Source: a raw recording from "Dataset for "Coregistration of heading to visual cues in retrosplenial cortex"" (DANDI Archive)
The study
The authors image calcium activity in posterior dysgranular retrosplenial cortex of awake, head-fixed mice inside a round, air-floated chamber with visual cues on its wall, to ask how this cortex relates the sense of heading to visual landmarks. Other recordings in the set use different ways of changing heading, other wall cues, or incoming axons.

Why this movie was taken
It is one of many recordings, not chosen for what it shows. A motor turns wall and floor around male mouse SKKS100 (Slc17a7-Cre, TITL-GCaMP6s). Excitatory neurons express GCaMP6s, which brightens when calcium rises with firing. Single two-photon fluorescence panel; 1.36 µm pixels, field about 650 µm. The clip covers 0 to 59.6 s of the first rotation block in 150 frames, each averaging 4 raw frames (about 0.4 s), so single spikes are not resolved. Heading starts at 130 degrees and advances about 19 degrees per second; full turns end at 18.8, 37.4 and 56.0 s. Cue positions and the exact lighting are not recorded. Timing assumes 10 raw frames/s, as in the paper, although the file states about 20. Sideways motion was corrected and the image lightly smoothed; focus shifts remain and bleaching is uncorrected. Contrast is fixed, and orientation may be rotated or mirrored.

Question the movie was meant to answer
Is the activity of individual neurons related to heading relative to the chamber, and if so how, across repeated turns?

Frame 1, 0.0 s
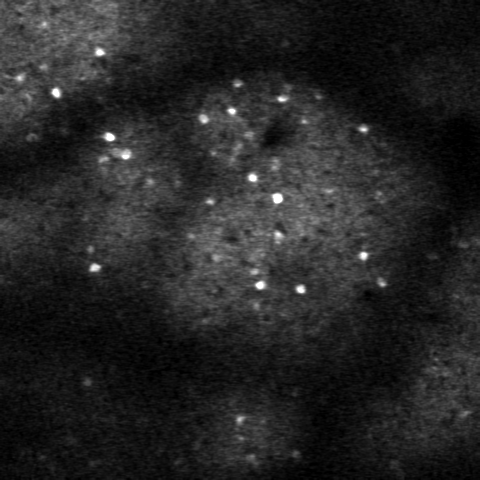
Excitatory neurons of dysgranular retrosplenial cortex are being filmed through their calcium. Spikes open voltage-gated calcium channels, and GCaMP6s brightens within a few hundred milliseconds, then fades over a second or more. From other work, this cortex receives heading signals from the anterior thalamus and visual input from neighbouring cortex, so it is well placed to tie the sense of direction to landmarks. Here the head stays still while wall and floor turn, so the semicircular canals should report no rotation. Any heading signal would have to come from sight, the moving floor, the animal's own stepping or elapsed time. A cell tied to heading should fire at the same angle on each of the three turns, about 18.6 s apart.

At the start, at 130 degrees, roughly two dozen compact cell bodies stand out from a dim haze of dendrites and axons, while many neighbours are barely visible. The bright ones may be firing, or may simply hold more indicator or resting calcium; one frame cannot separate these. One faint cell shows a ring, as expected when GCaMP stays out of the nucleus. The broad dark bands are probably shadows of surface vessels, so darkness there does not mean silence.

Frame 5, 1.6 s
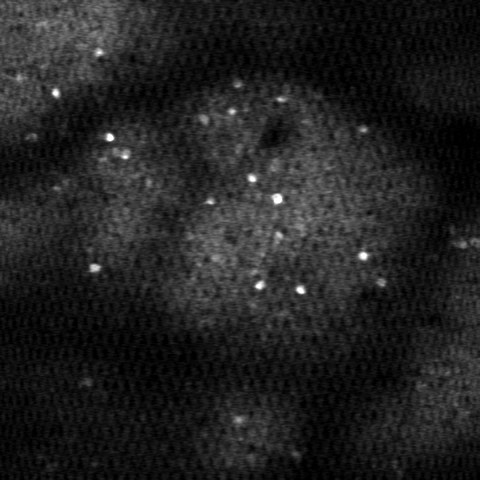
A scattered set of cells seems to be losing calcium while a few others gain it, as heading moves from 130 to about 160 degrees. Over 1.6 s, several cell bodies near the top of the central patch dim in steps, as does one by the upper corner. That pace fits GCaMP6s fading as calcium is pumped out after earlier firing. Two neighbours at the far edge brighten from about 1.2 s, and a faint cell on the opposite side also appears, perhaps because they began to fire.

A small focus shift is a strong rival: several fading cells lie together, and some now look more ring-like, as if cut through a different level. A regular interference pattern at 1.6 s also makes faint cells harder to compare.

The brightest central cells barely change, which fits high resting signal or sustained firing, though they may be too bright for this display to show modest changes. Tuning to heading cannot be judged until these angles return near 18.6 s.

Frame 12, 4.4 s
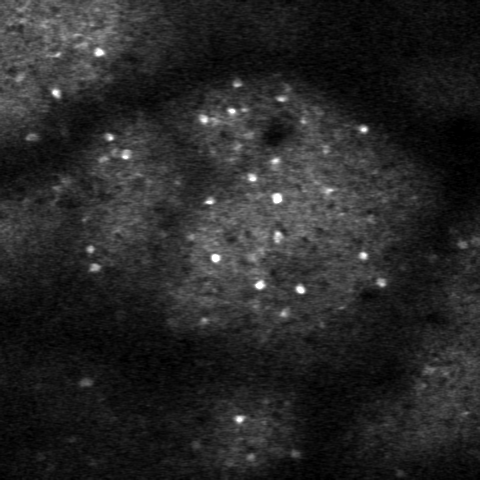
One excitatory neuron at the lower left edge of the central patch probably fires a burst, as heading passes from about 175 to 200 degrees. Its cell body is faint at 2.4 s, clear by 3.2 s, among the brightest by 3.6 s and still bright at 4.4 s. Nearby cells hold steady or dim as it rises, so a focus shift alone explains it poorly. This fits calcium building up over successive spikes. Two smaller risers, one at the left side and one right of the brightest central cell, appear by 3.6 to 4.0 s.

Between 4.0 and 4.4 s many scattered cells brighten together, including several at the top of the patch that had faded earlier. Shared drive, such as arousal or movement, could do this, but so could a return of focus, since fine detail also sharpens. One of the bright central cells dims until about 3.6 s and then recovers, so not all of that group was steady. The single burst becomes a heading candidate only if it recurs near 21 to 22 s.

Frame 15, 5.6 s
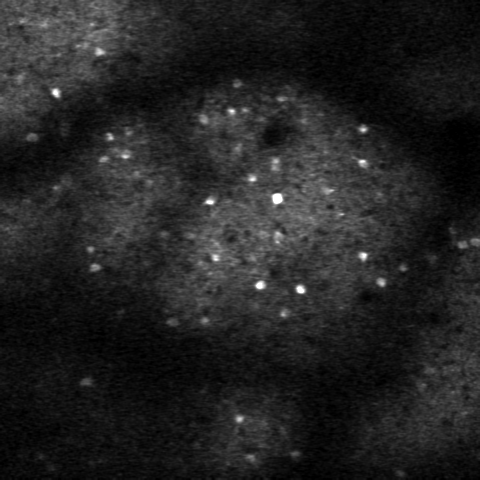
Activity appears to pass from one neuron to another as heading goes from about 215 to 240 degrees. A cell near the right shoulder of the central patch is hidden in the haze at 4.4 s, faint at 4.8 s and clear by 5.2 s, with a thin process, probably a dendrite, leading from it. That rise fits spikes adding calcium in soma and dendrite together. Meanwhile, a neuron at the lower left of the central patch, probably the one that burst near 3.6 s, fades steadily, as expected when firing stops and calcium is cleared.

Cells at the top of the patch dim again, so their shared brightening was brief. Depth movement could mimic some of this, since one cell above the brightest neuron now looks like two stacked bodies and faint cells emerge elsewhere. A large shift is unlikely, though, because the pattern of dark nuclei in the surrounding haze stays the same. The brightest neuron barely changes. For the new riser, recurrence near 24 s would support heading tuning.

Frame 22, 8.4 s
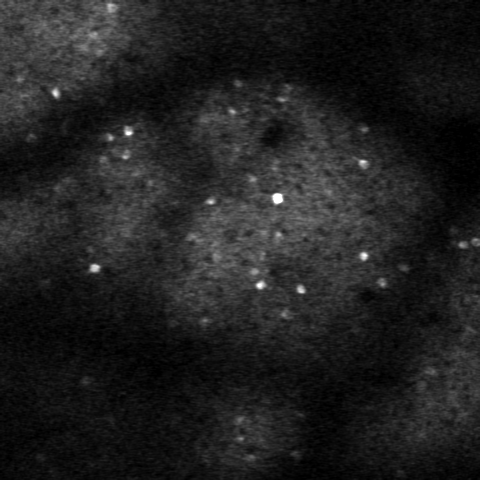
New neurons become active as heading goes from about 240 to 290 degrees, while many earlier ones lose calcium. Just above the left of the two bright cells low in the central patch, a neuron emerges at 6.0 s, peaks near 6.8 s, at about 260 degrees, and has largely faded by 8.4 s. That quick rise and slower fall fits a short burst. In the left-hand cluster, another is faint at 6.4 s, bright by 7.2 s and stays bright, so it probably keeps firing. A cell farther down the left side climbs more gradually.

Meanwhile cells at the top of the patch, near the brightest neuron and at its lower left dim. Falling shared drive or a depth shift could explain these losses, but the isolated risers are harder to attribute to focus alone. The right-shoulder cell remains visible across some 60 degrees, so any heading tuning would be broad or blurred by slow calcium clearance. The two sharp risers should return near 25 to 26 s if tied to heading.

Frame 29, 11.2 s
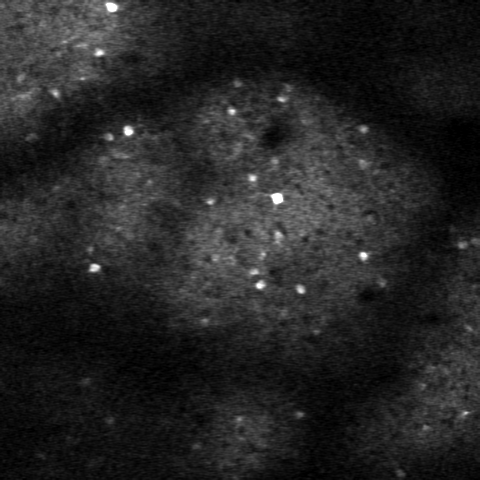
Activity continues to shift between neurons as heading passes from about 290 to 345 degrees. A neuron at the upper corner climbs steadily, from modest at 8.4 s to very bright by 10.4 s, and stays there, which fits repeated spikes outpacing calcium clearance. It was almost invisible at the start, so it is not the corner cell that faded near 130 to 160 degrees. That earlier cell is instead the neighbour that joins it at 10.8 s; having also brightened near 4.4 s, it is not confined to one heading. Fine processes appear around the pair at the same time, either because dendrites and axons gain calcium too or because depth has changed slightly.

The right-shoulder neuron fades gradually and is faint by 10.4 s, probably because firing has slowed or stopped. Its bright phase spanned roughly 90 degrees, partly stretched by GCaMP6s decay. The cell above the brightest neuron gains from 9.6 s, and several top and lower central cells sharpen at 11.2 s, perhaps from shared drive or refocusing. The left-cluster neuron stays bright, suggesting sustained firing. The corner rise should recur near 28 to 29 s if tied to heading.

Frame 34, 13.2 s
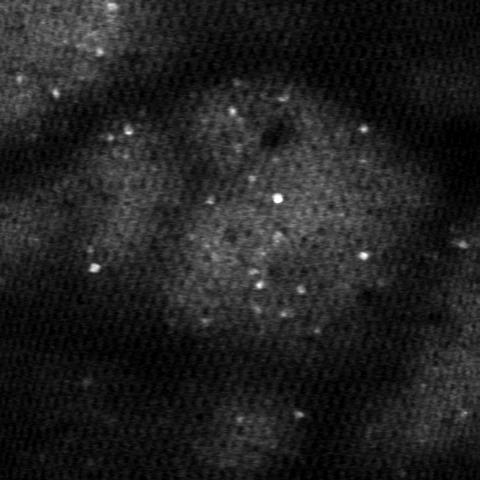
Several neurons that were strongly active are losing calcium while a smaller set gains it, as heading passes through 0 to about 25 degrees. The upper-corner neuron holds until about 12.0 s, then dims markedly by 13.2 s, and the left-cluster neuron also weakens. Both falls fit slowed firing followed by GCaMP6s decay. The cell above the brightest neuron drops sooner, by 12.0 s, so its gain was short.

Two neurons below the lower central pair emerge by 12.4 s and are clearer at 12.8 s. A cell at the upper right edge of the patch and one near the far left edge of the upper corner also brighten, probably from new spikes. The neuron low on the left side stays bright, so the losses are not uniform. Still, interference returns from 12.0 s and many cells soften together at 13.2 s, so a depth shift may exaggerate the fading. The new risers should recur near 31 s if tied to heading.

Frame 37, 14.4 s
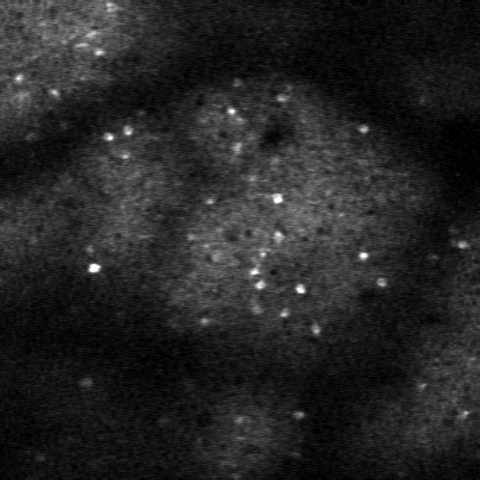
Many excitatory neurons gain signal together as heading passes from about 25 to 50 degrees, mostly in the last 0.4 s. The right cell of the lower central pair changes little until 14.0 s and then jumps, as does the cell just above the left of the pair; two left-cluster cells brighten as well. A neuron at the lower right edge of the central patch goes from almost invisible to a clear ring. A shared burst of spikes, perhaps from arousal or movement, could do this, and fine processes in the upper corner brighten simultaneously. Dark nuclei also look crisper, but the interference has just cleared and their arrangement is unchanged, so this is weak evidence for refocusing.

The neuron at the bottom edge of the patch is a better candidate for its own firing, since it climbs from 13.6 s onward. The brightest neuron softens slightly, so the gain is not uniform. The cell above the pair appears to be the one that peaked near 260 degrees; if it is spiking again, it is not confined to one heading. Recurrence near 33 s would test the others.

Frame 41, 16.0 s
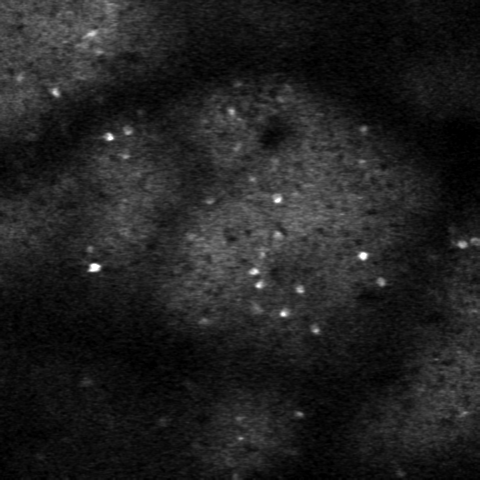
The shared rise of 14.4 s gives way to mixed activity as heading passes from about 50 to 75 degrees. The right cell of the lower central pair stays bright at 14.8 s, then dims by 15.2 s and further by 16.0 s, fitting a short burst followed by calcium clearance. The neuron just below and to its left does the opposite: it jumps by 14.8 s and stays bright, probably because its own spikes keep calcium high. In the left-hand cluster, one cell brightens by 15.6 s while its close neighbour fades, a divergence that a depth shift alone explains poorly. A cell at the far right edge also appears beside a steadier one by 16.0 s.

Most upper-corner cells and several at the top of the patch fade, although one lower corner cell gains by 14.8 s and holds. Falling shared drive or a new depth shift could explain the wider dimming. The neuron low on the left side remains bright, as it has since about 11 s, which could be broad heading tuning or one long firing episode. The new risers should recur near 33 to 34 s if tied to heading.

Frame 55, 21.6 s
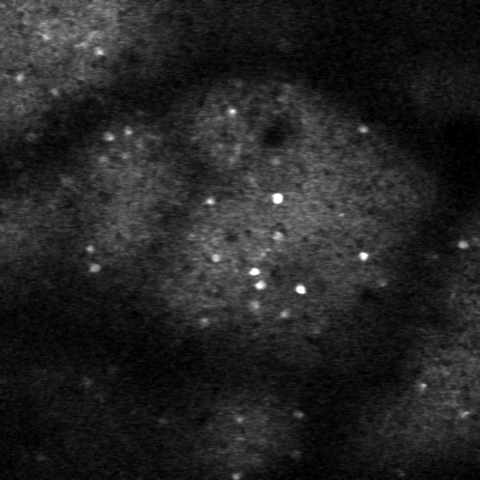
The second turn begins, and one left-cluster neuron gives the first clear repeat as heading goes from about 75 through 130 to 185 degrees. It keeps climbing from 16.0 s, is brightest at 18.0 to 18.8 s, near 120 to 135 degrees, and falls by half by 20.8 s. The same cell was among the brightest at 0 to 2 s, near 130 to 165 degrees, and dim between, so its firing may follow heading, although two passes could coincide by chance.

Other neurons change over. The right cell of the lower central pair brightens from 18.8 s and stays bright, while the neuron below and to its left is bright until 19.6 s and then fades, which focus alone explains poorly. The lower-left burst cell is dark at 21.2 s and emerges at 21.6 s, near 185 degrees, close to one full turn after its first rise.

The neuron low on the left side falls sharply by 18.0 s and stays dim, as if sustained firing stopped. It had been bright at 130 degrees at the start, so this looks more like one long episode than tuning. The cell above the pair's left member brightens and dims repeatedly.

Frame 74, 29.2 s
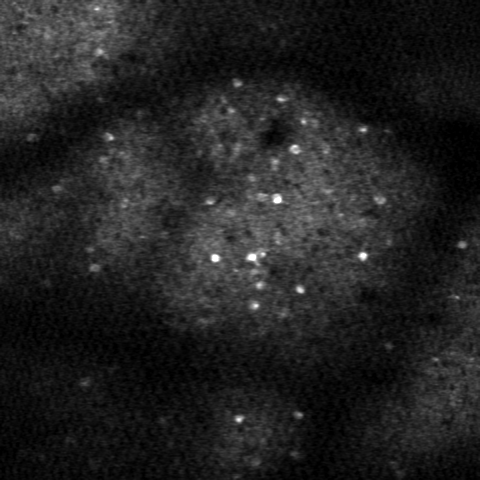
The lower-left burst neuron fires again one turn after its first burst, while many other first-turn events fail to repeat, as heading passes from about 185 to 335 degrees. It is among the brightest cells from 22.0 to 25.6 s, near 195 to 265 degrees; its first burst began near 185 degrees and faded by 240. It dims by 27.2 s and is bright again by 28.4 s, so its firing is not confined to those angles. A neuron near the bottom edge of the field also brightens by 22.8 s, as it did at 4.4 s. Many cells gained together at both times, so shared drive may explain part of these repeats.

The right-shoulder neuron returns at 23.2 to 24.0 s, near 220 to 235 degrees, but far weaker than before. Other candidates weaken: the neuron above the pair's left member, which first peaked near 260 degrees, fades by 25.6 s, and no left-cluster rise returns at 25 to 26 s. A different upper-corner cell is bright around 25.6 s and fades by 28.0 s.

From 28.4 s a ring-shaped cell near the dark vessel, a cell at the top of the lower central group and one beside the brightest neuron appear together. Interference makes it hard to tell shared spiking from changed focus.

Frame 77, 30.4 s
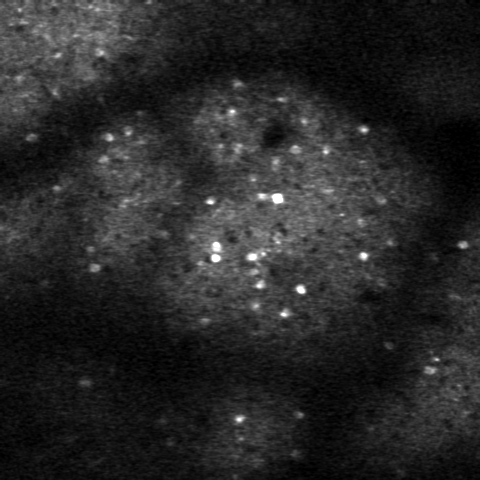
One excitatory neuron probably fires a strong burst as heading passes from about 335 to 355 degrees. It touches the lower-left burst cell, which is already bright; it is absent at 29.6 s, faint at 30.0 s and among the brightest at 30.4 s, while that neighbour barely changes. Such an abrupt, local rise favours calcium entry during spikes. A neuron at the lower right of the lower central group climbs more steadily, while one to its left dims.

Many other cells gain too, in the left cluster, near the top and at the far lower right, and the haze of dendrites and axons brightens by about 16%. Fine processes emerge in the upper corner, but the pattern of dark nuclei hardly changes, so shared calcium entry explains this surge better than a large depth shift. In other cortex, neuropil signals rise and fall coherently over at least 200 µm (PMC5519560). A weaker shared gain came at 11.2 s, almost the same phase of the first turn. This could reflect heading, but also movement repeating with the platform; a third occurrence near 48 to 49 s would strengthen the link to turn phase without separating those causes.

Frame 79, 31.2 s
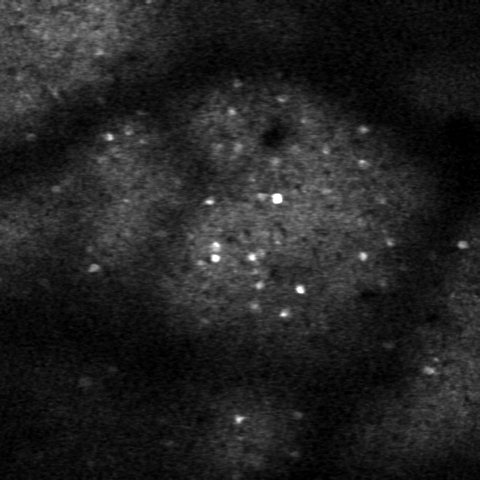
The shared surge ends as heading passes from about 355 to 10 degrees. The upper neuron of the touching pair starts to dim by 30.8 s and is clearly weaker by 31.2 s, while the cell beneath it stays bright. That fits spiking having stopped and calcium being cleared after a short burst.

A few neurons go against the trend. One on the right shoulder is nearly invisible at 30.4 s, appears by 30.8 s and holds, even as the cell just above it fades. By its place this is the shoulder neuron that was strongest near 260 degrees on the first turn, so it is not confined to one heading. The cell above it is the one that brightened at nearly this phase on the first turn, but it was already bright well before 30.4 s, so its repeat is weak too. In the left cluster, the neuron that peaked near 130 degrees brightens here while its lower neighbour dims, so it can also fire away from that heading. Such divergence suggests new spikes in individual cells.

Most other cells, the upper-corner processes and the haze weaken together, which fits shared drive falling away.

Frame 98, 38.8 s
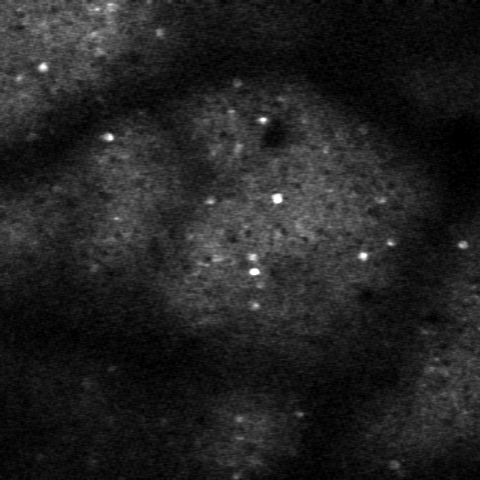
A left-cluster neuron becomes active near 130 degrees again, while others hand over around it, as heading passes from about 10 through 130 to 155 degrees. It gains from 35.2 s, near 90 degrees, is brightest around 37.6 s, near 135, and is still bright at 38.8 s. This is its third pass with strong signal at about this heading, after 0 to 2 s and 18.0 to 18.8 s, which makes it the best heading candidate so far. An upper-corner neuron rises from 34.0 s and is brightest near 37.2 s, but it was silent at this angle one turn earlier.

The touching pair left of the lower central group fades by 32.4 s and is lost in haze by 35.2 s, apart from a brief return of its lower cell near 37.2 s. The right cell of the lower central pair also falls away and stays dark at 130 degrees, where it had risen a turn before. The neuron above the pair's left member, hidden at 32.4 s, is bright by 33.6 s and stays so to 38.8 s; a plateau of 5 s outlasting GCaMP6s decay suggests repeated firing. One cell beside the dark vessel strengthens from 36.4 s. The neuron low on the left side only continues a slow decline, which fits no repeat.

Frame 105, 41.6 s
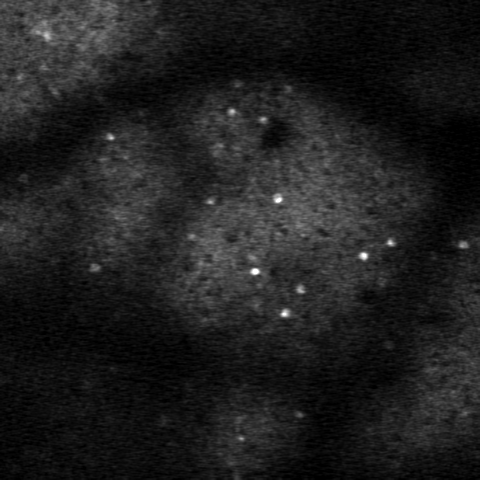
Two excitatory neurons of the lower central group become active in sequence as heading passes from about 155 to 210 degrees. The right cell of the original pair, dark a moment before, is faint at 39.2 s, clear by 39.6 to 40.0 s and already weakening at 41.6 s; the cell below and to its left is barely visible at 40.0 s, bright by 40.8 s and still bright at 41.6 s. Their staggered changes, while a cell to their left fades, fit separate spike trains better than a shared drive. On the previous turn these two also changed at different times, the right cell rising at 130 degrees rather than 170, so its timing is only roughly repeated.

The left-cluster candidate loses calcium beyond about 160 degrees, as it did on both earlier turns. Near the dark vessel, one neuron dims by 41.6 s after its left neighbour brightens by 40.8 s. In the upper corner the bright cell fades as the corner cell of 25.6 s and its processes return, and by 41.6 s even the brightest neurons weaken slightly.

The lower-left burst cell, due again near 40.8 s, shows no burst. It fired at this phase on the first two turns, so missing the third weakens it as a heading candidate, unless it has moved out of focus.

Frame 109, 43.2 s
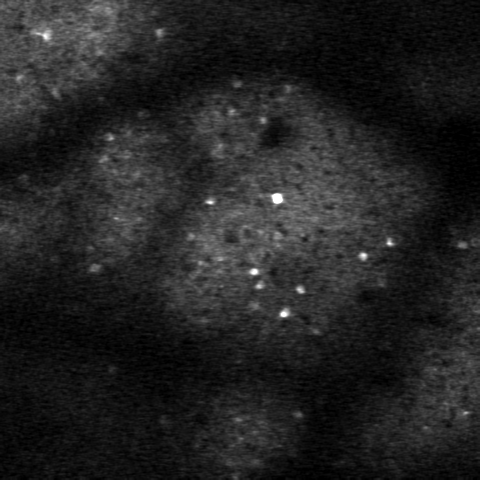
The brightest central neuron regains its usual signal as heading passes from about 210 to 240 degrees. Its soma is at one of its dimmest points at 41.6 s, shows a dim gap to 42.0 s, fills in by 42.4 s and then sits at the display limit. The haze dimmed and recovered at the same time, so renewed firing, returning shared drive or a small focus change could each explain it. It made a similar dip and recovery near 4.0 to 4.8 s, at about 205 to 220 degrees, but also dipped at other angles, so this gives little support for tuning.

The left cell of the original lower central pair, dark since about 33 s, emerges from 42.4 s and is clear by 43.2 s, while the cell above it changes little; that local rise fits new spikes. An upper-corner edge neuron also appears by 42.8 s. Meanwhile, cells near the dark vessel and in the left cluster dim, as expected if firing has slowed.

No right-shoulder neuron has appeared by 43.2 s, unlike at these angles on the first turn, which weakens that candidate.

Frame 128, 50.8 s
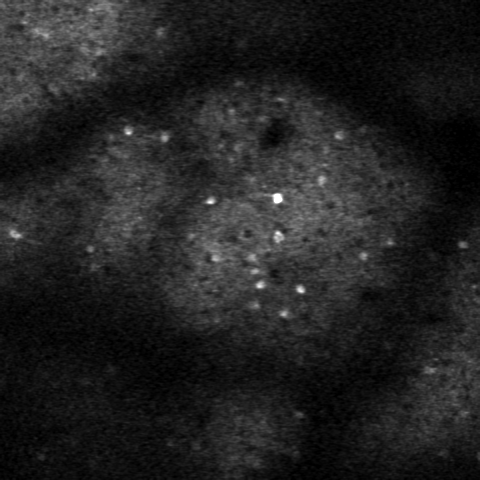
Several neurons of the lower central column probably fire bursts as heading passes from about 240 through 0 to 30 degrees. The lower of the bright cells strengthens at 44.0 to 44.4 s, is near its maximum from 46.0 s and holds until about 49.6 s. The cell at the top of the column emerges at 46.8 to 47.6 s, and the right cell of the original pair, to their right, gains last and peaks near 49.6 s, so focus or shared drive alone explains the sequence poorly. The neuron below it, bright at 43.2 s, fades by 45.6 s.

The left-cluster cell that was bright from 7.2 to 13 s appears again by 47.2 s and stays fairly bright; it gave only a brief small rise on the second turn. The ring-like cell below the brightest neuron gains gradually. The right-shoulder neuron of the first turn gives only a weak rise at 44.0 s, near 260 degrees.

Many cells gain by 47.2 s, near 320 degrees: a rough third repeat of the shared rise, somewhat early, so weak evidence for turn-locking. Two other right-shoulder neurons appear at 50.8 s, near 30 degrees. They lie at different places from the cells seen there on earlier turns, so they are new activity rather than a repeat.

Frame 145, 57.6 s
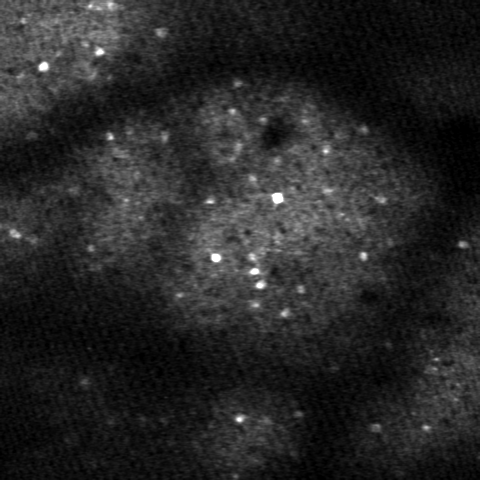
Active neurons change over again as heading passes from about 30 through 130 to 160 degrees. The ring-like cell below the brightest neuron, after a last gain near 52.4 s, and the cell to the right of the lower column lose calcium, both faint by about 55.6 s, as expected once firing slows. Meanwhile, an upper column neuron jumps between 54.4 and 55.2 s and stays bright, probably through repeated spikes. The neuron to its left, the lower-left burst cell, peaks near 55.2 s, dips slightly and recovers at 57.6 s, perhaps from two bursts.

The left-cluster candidate rises once more at 55.6 s, near 125 degrees. This is a fourth pass with a gain close to that heading, though now only about half as bright as before. In the upper corner, one neuron appears at 52.0 s, near 60 degrees, and is very bright by 55.6 s, much as it was from 34.0 to 38 s on the turn before. It was also faintly visible at 0.0 s but silent near 18.8 s, so it is a tentative broad candidate that missed one pass.

Of the two right-shoulder cells of 50.8 s, one is gone by 53.2 s and the other is weaker. At 57.6 s many cells and the haze brighten together, so shared drive or refocusing probably adds to the last gains.

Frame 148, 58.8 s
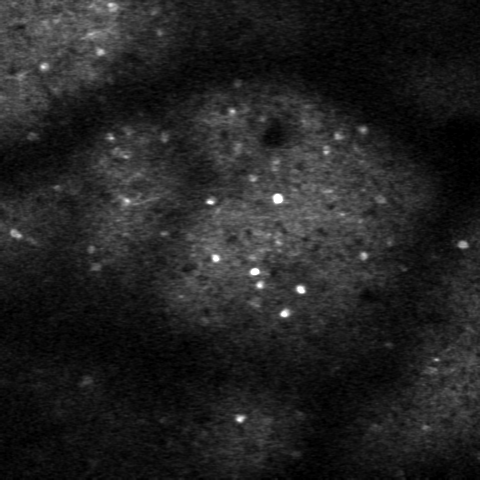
The right cell of the original lower central pair probably fires a strong burst as heading passes from about 160 to 185 degrees. It is faint at 57.6 s, clear by 58.0 s and among the brightest by 58.4 s, while the neuron below and to its left gains more gradually. The same two rose in sequence near 39.6 and 40.8 s, so the right cell has now turned on near 170 degrees on two successive passes. On the pass before it rose at 135 degrees and stayed bright for most of the turn, and it also peaked near 5 degrees at 49.6 s, so its preference is uncertain.

The uppermost and third cells of the column and the one to their left lose calcium, fitting slowed firing. The upper-corner neuron also fades as heading leaves about 165 degrees, as it did at similar angles by 40.8 s. Processes brighten there and in the left cluster, so a small depth change cannot be excluded, but two fades at the same angles keep this cell as a tentative candidate.

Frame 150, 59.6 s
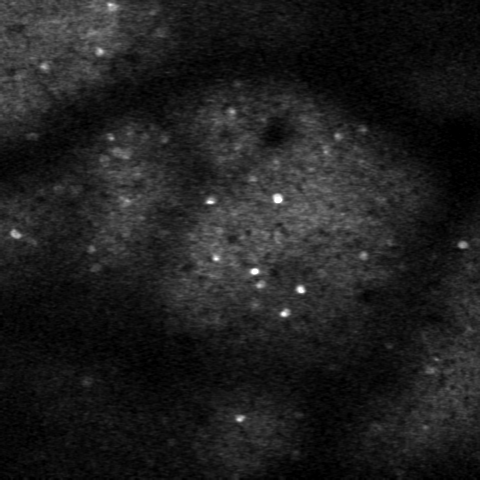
Several excitatory neurons lose calcium as heading passes from about 185 to 200 degrees, with no clear new burst. The cell left of the lower central column and the one just below the column's bright upper neuron dim in two steps, continuing their earlier decline, as expected once firing slows and GCaMP6s decays. The neuron to the right of the column stays almost as bright as at 58.8 s; continued spikes could do this, but 0.8 s is short enough for slow decay from its burst. The haze, and processes in the upper corner and left cluster, also weaken, so the shared surge has ended.

Across just over three turns, this field shows shifting sets of active neurons, with little sign that the population repeats at each heading. One left-cluster neuron is the exception worth following: it was strong near 130 degrees at the start and at the end of the first two turns, and gained more weakly at the end of the third. It also fired modestly elsewhere, and three turns cannot rule out chance. The upper-corner cell missed one pass, and the right-of-column cell was bright over too many angles. Weak tuning is not excluded; testing it needs depth-checked traces over more turns.

